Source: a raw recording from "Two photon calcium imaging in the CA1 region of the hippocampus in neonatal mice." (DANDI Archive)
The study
The authors image hippocampal CA1 by two-photon microscopy in awake, head-fixed mouse pups 5 to 12 days old, usually while recording spontaneous movements, to ask how pyramidal cell and interneuron activity relates to movement and whether this changes with age.

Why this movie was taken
It samples spontaneous activity at postnatal day 12 in a wild-type SWISS pup (190828_190909), lower part of the pyramidal cell layer. GCaMP6s, from a virus injected into the ventricle at P0, is expressed in pyramidal cells and interneurons; grey brightens when calcium rises. No marker separates the cell types. One panel, one focal plane, nominally 1 µm per displayed pixel (about 368 by 370 µm). The clip is a 59.36 s excerpt of a longer recording: 168 frames about 0.36 s apart, each averaging 3 raw frames (8.44 Hz), so faster events are blurred. Motion-corrected by the authors, lightly smoothed, fixed contrast, gamma 0.8; body movements can still shift the focal plane. Recorded behaviour: complex movements at 7.8-10.1, 22.4-23.5 and 35.8-37.2 s; a twitch at 54.3 s. No stimulus was given.

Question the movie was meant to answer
Which cells change in brightness, when, and does this bear any relation to the pup's movements?

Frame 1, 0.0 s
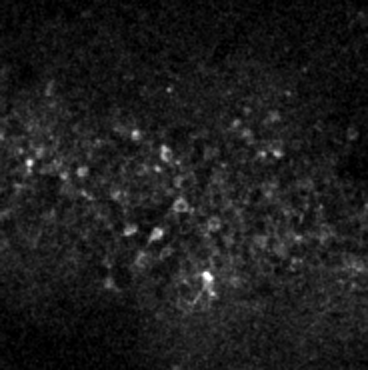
The deep part of the CA1 pyramidal layer in this awake P12 pup appears quiet, with scattered GCaMP6s-bright cells among many dim neurons and no broad population event. One frame cannot separate a firing cell from one that simply carries more sensor, so this is a baseline to compare against.

Excitatory pyramidal cells pack this layer, and GABAergic interneurons contact their somata and dendrites. Spikes open voltage-gated calcium channels; calcium binds GCaMP6s, which brightens within a few hundred milliseconds and fades over a second or more, outlasting the spikes. Several somata near the centre show as rings because the sensor fills the cytoplasm and is largely kept out of the nucleus. A few are filled throughout, perhaps from heavy expression, high calcium or a plane that misses the nucleus. The brightest cell, at the layer's lower edge, extends branching processes; it could be an interneuron or a strongly expressing pyramidal cell, and shape alone does not settle it.

In younger pups, twitches and movements often recruit CA1 through sensory feedback; other work indicates that during the second postnatal week growing perisomatic inhibition weakens or reverses this coupling. The recording asks which relation holds here, with the first movement still about 8 s away.

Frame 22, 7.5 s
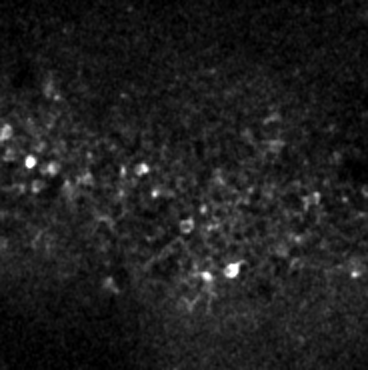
CA1 is sparsely but continuously active while no movement is recorded: different neurons fire in turn, with no population burst. Two somata near the lower edge of the layer fade from 0.0 to 2.5 s, so the first note's "quiet" should read "sparsely active". A cell touching the branched neuron is bright at 1.4 s and dim by 3.6 s, and another at the left margin is bright at 3.6-5.0 s, then fades. Meanwhile the branched neuron stays in place and visible, so focal drift is an unlikely cause of such scattered changes.

A compact soma on the left is strongly bright by 3.6 s, weakens at 6.4 s and brightens again by 7.5 s, probably from repeated spiking. By 7.5 s a soma beside the branched neuron, dark at 6.4 s, has brightened along with a short process, suggesting a fresh burst. These cells are probably driven by ongoing local or entorhinal input, although movement begins so soon afterward that the last rises cannot be cleanly separated from its preparation or onset.

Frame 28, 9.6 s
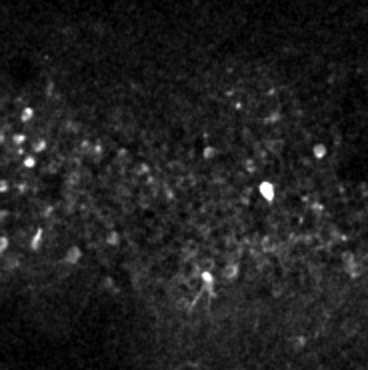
As the pup makes its first recorded complex movement, a few compact, evenly filled CA1 neurons become and stay bright, while the brain shifts briefly relative to the focal plane. From 7.8 to 8.5 s the branched neuron's soma broadens, and by 8.9 s it has largely narrowed again with two processes in clear view. Its neighbour is cut as a compact soma, then as an elongated process, and finally as a dim ring. Changes confined to that second cannot be read as recruitment, because calcium alone would not redraw so many outlines together.

The cells that rise from 8.5 s and outlast the shift are better evidence of firing. A large soma right of centre is intense by 8.9 s and still intense at 9.6 s; an elongated cell on the left climbs step by step over the same frames; and a soma at the upper left and one at the upper right of the layer brighten with them. Movement feedback could be driving this small group, which may be interneurons, though their timing alone cannot identify them and the shift may have helped bring them into view. The compact left soma was already bright and stays so. The rest of the layer shows no comparable burst. The soma called freshly active at 7.5 s began to rise by about 7.1 s, before the shift.

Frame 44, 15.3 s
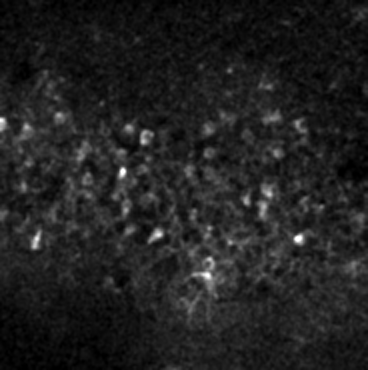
After the movement ends at about 10.1 s, CA1 goes back to sparse, staggered firing, and then from about 13.9 s begins to recruit more neurons although no movement is recorded. While most outlines hold still, a ring-shaped soma left of centre is bright at 10.7 s, weaker at 11.4 s and lost by 12.4 s. The cell right of the branched neuron also brightens, then fades, and a cell with a process at the right margin is bright at 12.4 s and declines. These rises and slower decays fit brief spike bursts followed by calcium clearance. Their scatter suggests varied local input rather than one shared sensory volley.

At 13.9-14.2 s about twenty cell-sized profiles brighten sharply within two frames, and almost none dims abruptly. A move to another depth would remove cells as readily as it added them, so a small co-active group is the better reading, probably sharing local or entorhinal input. The ring-shaped cell just above the branched neuron shows it best: it rises in one frame at 13.9 s in the outline it had at 1.4 s, then decays over about 2 s. The branched neuron's sideways process sharpens too, so slight drift may contribute. The large soma right of centre, bright since the movement, fades smoothly from 13.5 to 15.3 s, as calcium clearance predicts; this supports a real burst over heavy expression.

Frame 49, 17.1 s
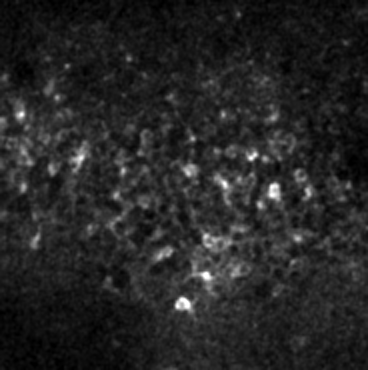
CA1 keeps recruiting neurons in a staggered build-up that now lifts the whole layer, although no movement is recorded. Around 16.7 s about a dozen cell-sized profiles brighten together while none is abruptly lost, and the diffuse glow between cells, largely fine dendrites and axons, has been climbing since about 14 s. Shared local or entorhinal excitation would produce this, and it is hard to explain by the plane simply exchanging one set of cells for another.

The clearest single burst lies just below the branched neuron: a soma appears as a dim ring at 16.7 s and is much brighter by 17.1 s, while most neighbouring outlines barely change. Above the branched neuron, another ring-shaped soma brightens abruptly at 16.0 s and then weakens, as the ring touching the branched neuron fades. The 16.7 s group includes a soma right of centre, which touches but is distinct from the large one that stayed bright after the first movement, and an elongated cell on the left.

The branched neuron's lower processes fade somewhat while its soma and sideways process remain, so a small depth change may add to the picture. The gradual dimming of two compact bright somata fits calcium clearance. The build-up shows that CA1 activity does not require movement.

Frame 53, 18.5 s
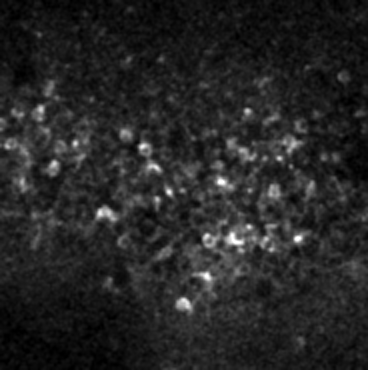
CA1 recruits a scattered group of neurons one after another over about a second, denser than before but still well short of a layer-wide burst. No movement is recorded, and the next begins almost 4 s later. A ring-shaped soma left of centre and a cap-shaped one at the layer's left lower side appear by 17.4 s and brighten further by 17.8 s. An angular cell near the ring above the branched neuron follows at 17.8 s, and a compact soma farther right at 18.1 s.

The branched neuron and its sideways process barely change, so fresh spiking is more plausible than another large slip. One central cell does change outline, from elongated to compact, so a small depth shift may contribute. Onsets spread over several frames argue against one brief shared volley and fit staggered recruitment, probably through local or entorhinal input.

Meanwhile the large soma right of centre and the elongated left cell fade, as calcium clearance would predict. The soma below the branched neuron stays bright, consistent with GCaMP6s's slow decay or continued firing.

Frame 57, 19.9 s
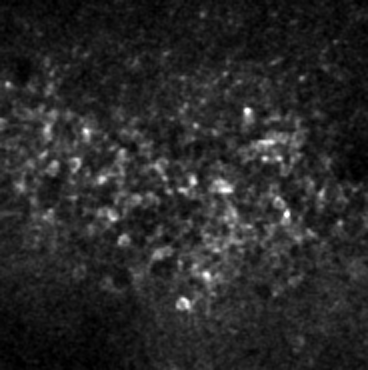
CA1 recruits neurons faster still: about thirty cell-sized profiles brighten sharply between 19.2 and 19.5 s, with no movement recorded. Almost no bright cell is lost abruptly over the same frames, and the unlabelled gaps near the branched neuron keep their places, so firing explains this turnover better than a slide to a different depth. Excitation shared through local or entorhinal connections could drive it, and the glow between cells continues to rise with it.

The ring above the branched neuron, its angular partner and the ring left of centre all weaken by 19.5 s, as calcium is cleared from bursts about a second earlier; this supports the staggered recruitment proposed at 18.5 s. The soma below the branched neuron brightens again at about 19.2 s in the same crescent outline, so it is probably firing a second burst. A compact soma on the right brightens from 19.2 to 19.5 s and stays bright while the ring touching it does not brighten.

The branched neuron's sideways process dims a little from 18.8 s, so some drift remains possible. The onsets are spread over many frames, which makes this a dense build-up rather than one synchronous burst.

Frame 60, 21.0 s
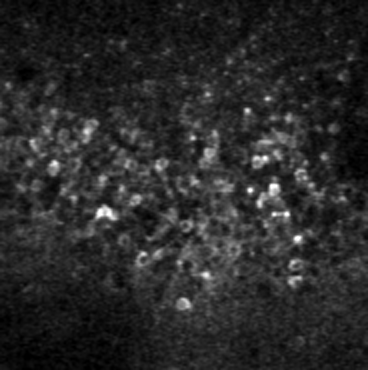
CA1 reaches its densest activity so far: by 21.0 s roughly three times as many cell-sized profiles are bright as at 13.5 s, and the whole layer glows nearly half again as strongly as at 12-13 s. At 20.6-21.0 s some 25 profiles brighten sharply while hardly any is lost abruptly, so near-synchronous firing is a better explanation than a slide to another depth. Most of the glow between cells probably comes from calcium in fine dendrites and axons, which would rise as the network excites itself.

The best firing candidates are cells already outlined at 20.6 s: the arched pair on the left, a compact soma right of centre and a ring above it all become much brighter one frame later. The arched pair is the cap-shaped soma that fired from 17.4 s, and the compact soma was bright at 16.7-17.1 s, so both are firing again while their earlier calcium is still clearing.

The elongated central cell fades steadily, as calcium clearance would predict. A bright cell on the right that shrinks to a spot and becomes two joined spots shows that slight drift may still contribute. Movement is over a second away, so its feedback cannot have caused this build-up.

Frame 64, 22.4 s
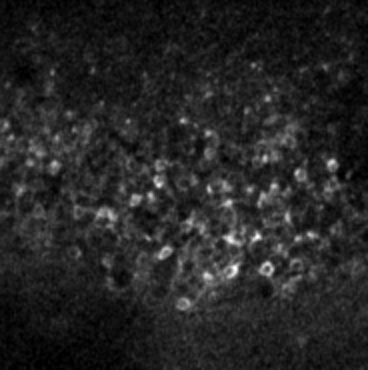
CA1's build-up peaks at about 21.3 s and starts to subside roughly a second before the second complex movement. Fewer neurons begin to fire in each frame, the number of bright profiles falls by about a quarter by 22.4 s, and the glow of the layer begins to drop. The decline starts before the recorded movement, so sensory feedback cannot have begun it; recruited inhibition, spent excitation or a change of state that leads into movement are all possible.

Individual neurons still fire. A ring-shaped soma at the layer's lower right is absent at 21.7 s, a dim ring at 22.0 s and bright in the same outline at 22.4 s, as cytoplasmic calcium would build during a spike burst. Several somata, including one near the right margin and a ring near the lower centre, just right of the branched neuron, appear at 21.7 s and brighten further by 22.0 s. They may share input; a ring on the lower left fades as its elongated neighbour sharpens, so slight drift may add to this.

The arched pair and the compact right soma dim gradually while holding position, which fits calcium clearance and supports their burst at 21.0 s.

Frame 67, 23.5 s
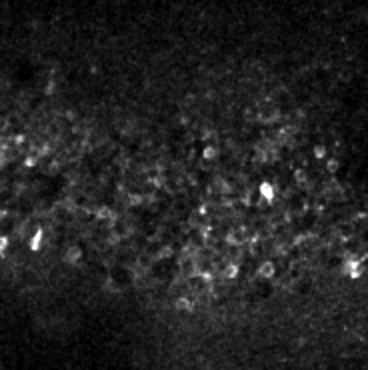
During the second complex movement, a few CA1 cells become very bright while most of the layer dims and few new neurons fire. A soma right of centre goes from a dim ring at 22.7 s to brighter at 23.1 s and intensely filled by 23.5 s. An elongated cell on the left climbs over the same frames, a cell with a process at the right margin appears by 22.7 s and strengthens, and a soma at the upper right brightens by 23.1 s. Stepwise rises fit calcium accumulating during bursts.

The soma right of centre, the elongated left cell and the upper-right soma also rose during the first movement, so repeated movement-related firing is now a reasonable proposal. These cells could be interneurons excited by movement feedback, whose inhibition helps quiet their neighbours; no marker in this recording confirms that. The branched neuron's visible processes change modestly, so a small depth shift may contribute, but its soma does not broaden as it did in the first movement.

The lower-right ring fades largely in place, supporting its burst at 22.4 s, with calcium now clearing. The wider dimming continues a decline that began before the movement, so it cannot be credited to the movement alone.

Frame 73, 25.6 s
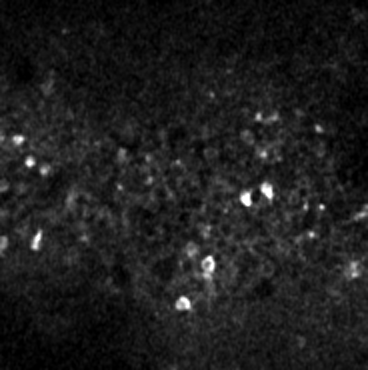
After the second movement ends, CA1 falls into a lull: from about 24.2 to 24.9 s almost no neuron starts to fire, and the raised glow of the layer drains back towards its earlier level by 25.6 s. Fewer spikes followed by calcium clearance would produce this, and inhibition set off by the movement may contribute, but the decline began before the movement.

The few bursts that do occur are clear, because the bright soma right of centre and the elongated left cell keep their outlines. A soma beside the bright one goes from faint to intense by 23.8 s. The soma below the branched neuron, at the layer's lower edge, goes from a dim ring to bright at 24.5 s; it also fired at 17.1 s, so the same cell is bursting again. A ring just above the branched neuron emerges at 25.2 s and strengthens by 25.6 s, as it did at 1.4 and 13.9 s.

Onsets spread over nearly 2 s do not fit a single movement-locked volley; local or entorhinal input is more likely, although delayed feedback remains possible. Two rings at the lower centre and right, and the right-margin soma, fade in place, consistent with calcium clearance. The two long-bright cells decline only slowly, as continued firing or strong expression could explain.

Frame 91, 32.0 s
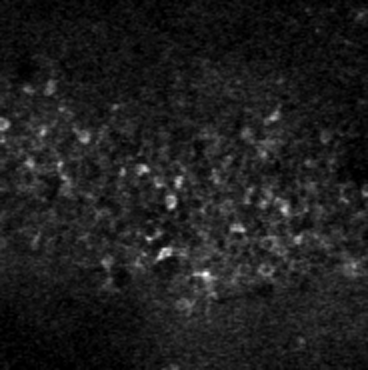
Several of the brightest CA1 neurons wind down together over 2-3 s after the second movement, most likely as calcium is cleared once their bursts end. The lower-edge soma gives the best evidence: by 27.7 s it has faded to a dim ring, yet it keeps its place and outline to 32.0 s. The bright pair right of centre and the elongated left cell also dim while still visible, so strong expression alone no longer explains their earlier brightness. The ring above the branched neuron fades too, but that neuron's sideways process emerges at 27.7 s, so drift may help.

Sparse firing then continues without recorded movement. The left cell of the pair brightens again at 29.9 s and dims by 30.9 s, probably a fresh burst, and a compact soma to the right is bright at 29.9-30.9 s. At 32.0 s an angular cell beside the branched neuron and several central somata appear together, either a small co-active group or another depth shift. Most neurons never join a common burst.

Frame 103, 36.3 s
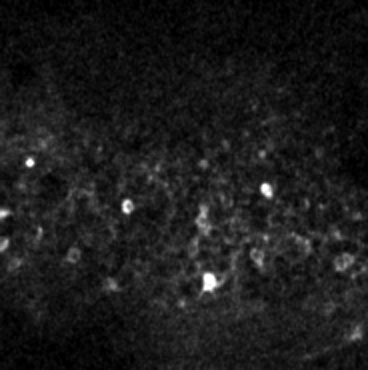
CA1 keeps firing sparsely before the third complex movement, quietens slightly over the last 2 s, then shifts in depth as the movement starts at 35.8 s. The clearest early burst is in a ring-shaped soma well to the right of the branched neuron, which brightens at 32.7 s and fades by 34.1 s in the same outline; it is the ring that fired at 22.4 s. A central ring likewise strengthens from 34.8 to 35.5 s, before movement feedback could drive it.

By 34.8 s two compact somata, left and right of centre, are intensely bright. The right one is the soma that brightened during the first two movements, here rising about a second before a movement, so its firing is not tied to movement feedback alone. The left one is a new cell, roughly 95 µm from the elongated left cell; it jumps from dim to intense within a frame or two and then declines, as a burst would make it do.

At 36.3 s the branched neuron's soma is broad and intense, as in the first movement; the left compact cell turns from filled to ring-like, and the central ring becomes elongated. These reshaped outlines indicate a new plane, so neither the branched neuron's brightening nor the momentary loss of other cells can be assigned to movement-driven excitation or inhibition. No layer-wide rise appears.

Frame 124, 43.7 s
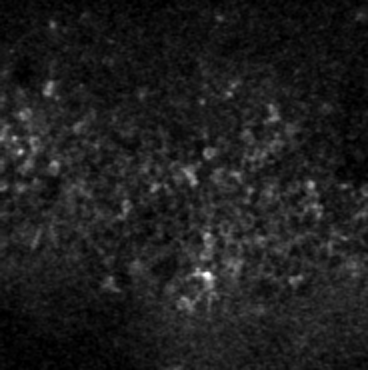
As the third movement continues to about 37.2 s, the plane recovers and a few compact CA1 cells stand out; the rest of the layer then falls nearly silent before sparse firing resumes. The branched neuron regains its narrow soma and processes by 36.6-37.0 s. A soma at the upper left goes from dark to intense over the same frames and stays so for about 4 s, and the compact far-left soma is bright from 36.3 s. The upper-left cell also rose in the first movement, so movement-related firing is plausible, although the plane was still settling. Very few neurons begin to fire from 38.4 to 39.1 s, as happened after the second movement.

The clearest burst is in the soma just right of the branched neuron: dim at 37.7 s, it is intense by 38.7 s, a bright ring at 39.8 s and faint by 42.7 s, while the branched neuron stays in place. A ring above them is bright from 39.8 to 40.5 s. This stagger does not fit one shared movement-locked volley, though delayed feedback could have helped trigger the first burst.

The compact soma right of centre fades where it sits from 37.7 to 42.7 s, as does the upper-left one after about 41 s, so spiking probably loaded them with calcium that is now clearing. At 42.7-43.7 s the branched neuron's sideways process brightens; a local calcium rise or slight drift could explain it.

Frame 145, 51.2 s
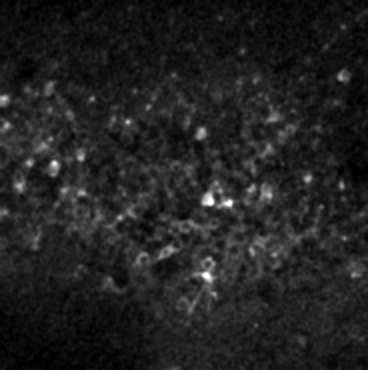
CA1 continues sparse firing with no recorded movement, sinks to near silence at 48.3-49.0 s, and then recruits a group of neurons abruptly at about 50.5 s. In that one frame about a dozen cell-sized profiles brighten sharply while only two are lost, and the branched neuron keeps its outline. A depth shift would not be so one-sided, so this is probably a small synchronous network event driven by shared excitation. The two central somata that shine at 51.2 s start here. The twitch, almost 4 s later, cannot be the trigger.

Earlier, the clearest burst is in the elongated cell on the left: a faint streak at 43.7 s, it is bright by 46.2 s, peaks near 47.6 s and sinks back by 51.2 s in the same outline, as calcium loads and then clears. The compact far-left soma above it, bright in the opening seconds and in the third movement, is intense at 46.2-47.6 s and declines over the next 3-4 s. The two may share input, and here they fire without movement.

A central soma flares at 44.1-44.8 s and is dim again by 46.2 s; its neighbour changes outline, so brief drift may contribute. The branched neuron dims gradually to about 49 s and then recovers, while the ring above it, seen firing before, brightens from 48 s.

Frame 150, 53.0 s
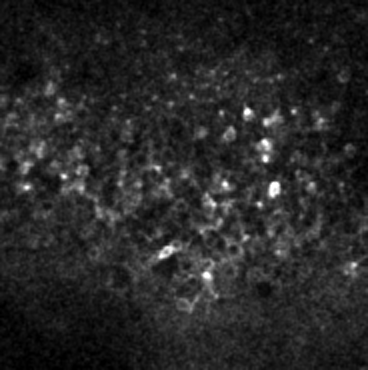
CA1 builds up activity a second time, over a second before the twitch, with new neurons starting to fire in every frame and the whole layer brightening. About seven to nine cell-sized profiles brighten sharply per frame from 51.9 to 52.6 s, and seventeen at 53.0 s, while only two or three at most are lost abruptly in any frame. Staggered recruitment through shared local or entorhinal excitation explains this one-sided change better than a slide to a new depth. It resembles the build-up of 14-21 s, and the twitch has not yet happened, so its feedback cannot be the cause.

The two central somata bright at 51.2 s dim together between 51.5 and 52.3 s in place, as calcium clears after their shared burst. The ring above the branched neuron brightens by 51.5-51.9 s, then fades, after another burst of its own. A soma in the upper right of the layer emerges at 52.3 s and strengthens by 52.6 s. The intense soma right of centre appears abruptly at 53.0 s; it is the cell that fired at 16.7 and 21.0 s, the close neighbour of the soma that brightened in the movements.

The branched neuron's sideways process is gone by 52.6 s, so slight drift may still contribute.

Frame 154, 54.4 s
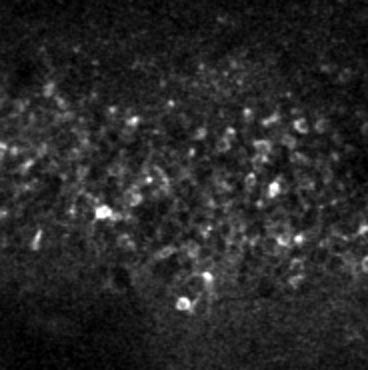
CA1's second build-up reaches its peak just before the twitch at 54.3 s: about four times as many cell-sized profiles are bright as at 48-49 s, and the glow of the layer and of the fine processes beside it is close to its 21 s maximum. Twelve profiles brighten sharply at 53.3 s and none is lost, so this is mostly firing. It precedes the twitch, so sensory feedback cannot have started it.

The best single case is the soma below the branched neuron: a dim ring at 53.0 s, it strengthens at 53.3 s and is intense by 53.7 s in the same place, as a burst would load its cytoplasm with calcium. The arched soma on the left becomes intense at 54.0 s. Both cells, and the soma right of centre, also fired in the build-up of 14-21 s, so CA1 may be reusing part of the same group, although one repeat could be chance.

The elongated cell above the branched neuron dims, probably as calcium clears. In the last frame, which overlaps the twitch, the elongated left cell that rose in the first two movements starts to brighten again. New losses appear alongside new onsets, so the build-up is probably turning over, but GCaMP6s reports any twitch effect with a lag.

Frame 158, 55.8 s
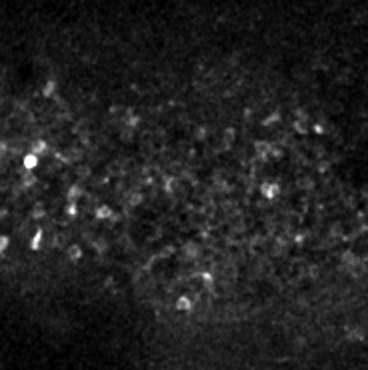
In the 1.5 s after the twitch, a few filled neurons on the left of CA1 become intense while new firing elsewhere falls away and the layer dims. Only one to four cell-sized profiles per frame now brighten sharply, against a dozen or more at 53.0-53.3 s. The timing fits twitch feedback exciting a few cells, possibly interneurons whose inhibition quiets the pyramidal cells, but a build-up that was spending itself would also subside.

The elongated left cell is bright by 54.7 s; it rose in the first two movements as well, which strengthens the case for movement-related firing. The compact far-left soma, bright from early in the third movement, is intense by 55.1-55.8 s. Both also fired at 45-48 s without movement, so a twitch is not required. A small soma with a thin process goes from faint to bright by 54.7-55.1 s.

The arched left soma that was intense at 54.0 s fades steadily to a dim ring in the same place, and the soma below the branched neuron dims in place, both as calcium clearance predicts. The soma right of centre turns lobed because it fades while its close neighbour, the one active in the movements, brightens. The branched neuron's sideways process returns, so slight drift is possible. One twitch alone cannot establish selective excitation or inhibition.

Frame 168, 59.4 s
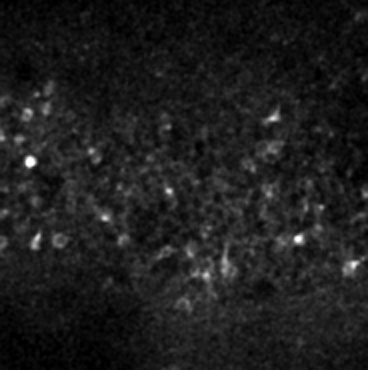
CA1 ends the excerpt with sparse, staggered firing; the layer has returned to its low level and no layer-wide burst follows the twitch. The clearest burst is in the ring-shaped soma just right of the branched neuron, which also fired at 7.5 and 38 s: absent at 56.5 s, it is bright by 56.9-57.6 s and then dims in the same outline through 58.6 s, as calcium clears. Its onset more than 2 s after the twitch makes direct sensory feedback an unlikely trigger.

The small left soma with the thin process and the soma right of centre fade largely in place by 58.3 s, consistent with their activity ending. The far-left soma stays intense for over 4 s, partly at the top of the display range. It faded between earlier bright periods, so strong expression alone does not explain it; prolonged firing after the twitch is more likely.

Several upper-left rings emerge together at 58.3-58.6 s, probably a small co-active group, since no bright cells are lost then; an elongated profile replaces the fading ring by 59.4 s, so drift may contribute. Across the excerpt, activity continues without movement, a few filled cells brighten at more than one movement, and fewer neurons start to fire after each movement than before it. Four events in one pup make this suggestive rather than established.

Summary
In this P12 CA1 layer, pyramidal cells and interneurons excite and inhibit one another while receiving entorhinal and sensory input. Spikes admit calcium, which GCaMP6s reports with a decay of a second or more. Scattered neurons fired throughout the minute, and twice the layer built up without recorded movement: from about 14 to 21 s and from 50.5 to 54 s. In each, many neurons brightened in staggered fashion, bright profiles rose three- to fourfold, and the glow of fine processes rose nearly half again. The first waned from about 21.3 s, before the second movement; the second waned around the twitch. Sharp brightenings outnumbered sharp losses about ten to one, so most turnover was firing rather than depth change. Clear depth shifts occurred at 8.2-8.5 and 36.3 s, as two of the movements began.

Several cells fired repeatedly in a stable outline: the soma below the branched neuron (17.1, 24.5, 53.7 s), the ring above it (1.4, 13.9, 25.6, 48.3, 51.7 s) and the soma to its right (7.5, 38.7, 57 s). Staggered onsets fit local or entorhinal input, which the movie cannot identify.

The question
Partly answered. Many neurons change without any movement, including during the two largest build-ups. Two relations to movement stand out. First, a few filled cells brightened at several events: the elongated left cell in the first two movements and at the twitch, the far-left soma in the second and third movements and at the twitch, the soma right of centre in the first two movements, and an upper-right soma in all three. Eight sites rose at three or more of the four events, against fewer than one expected when onset times were shifted. Some also fired at 34-35 or 45-48 s without movement. Second, fewer neurons began firing in the 2-3 s after every event than before it. This fits inhibition recruited around movement, but two of the falls ended build-ups, one of which was already waning. Depth shifts blur the first and third movements. Four events in one pup are suggestive only, and one age cannot show a developmental change.

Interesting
1. The cells that brighten with several movements are compact or elongated and evenly filled, unlike the ring-shaped majority. They might be interneurons driven by movement; in adult CA1, early-born GABAergic cells are recruited during locomotion [PMC7486410]. Confidence is low to moderate. Imaging with a GAD67 reporter and a calcium-independent label over many movements would test it.

2. The arched left soma, a soma right of centre and the soma below the branched neuron all fired in both build-ups (16.7-21 and 53-54 s). CA1 may reuse an assembly. Confidence is low, with two occurrences and possible slight drift. Longer recordings compared with shuffled event times would test it.

3. The far-left soma is intense at 3.6-10, 36-38, 46-48 and 55-59 s and dim between, so it is not merely an overexpressing cell. It could be an interneuron with prolonged bursts. Confidence is moderate for real activity, low for identity. Cell-attached recording during imaging, then GAD67 staining, would settle it.

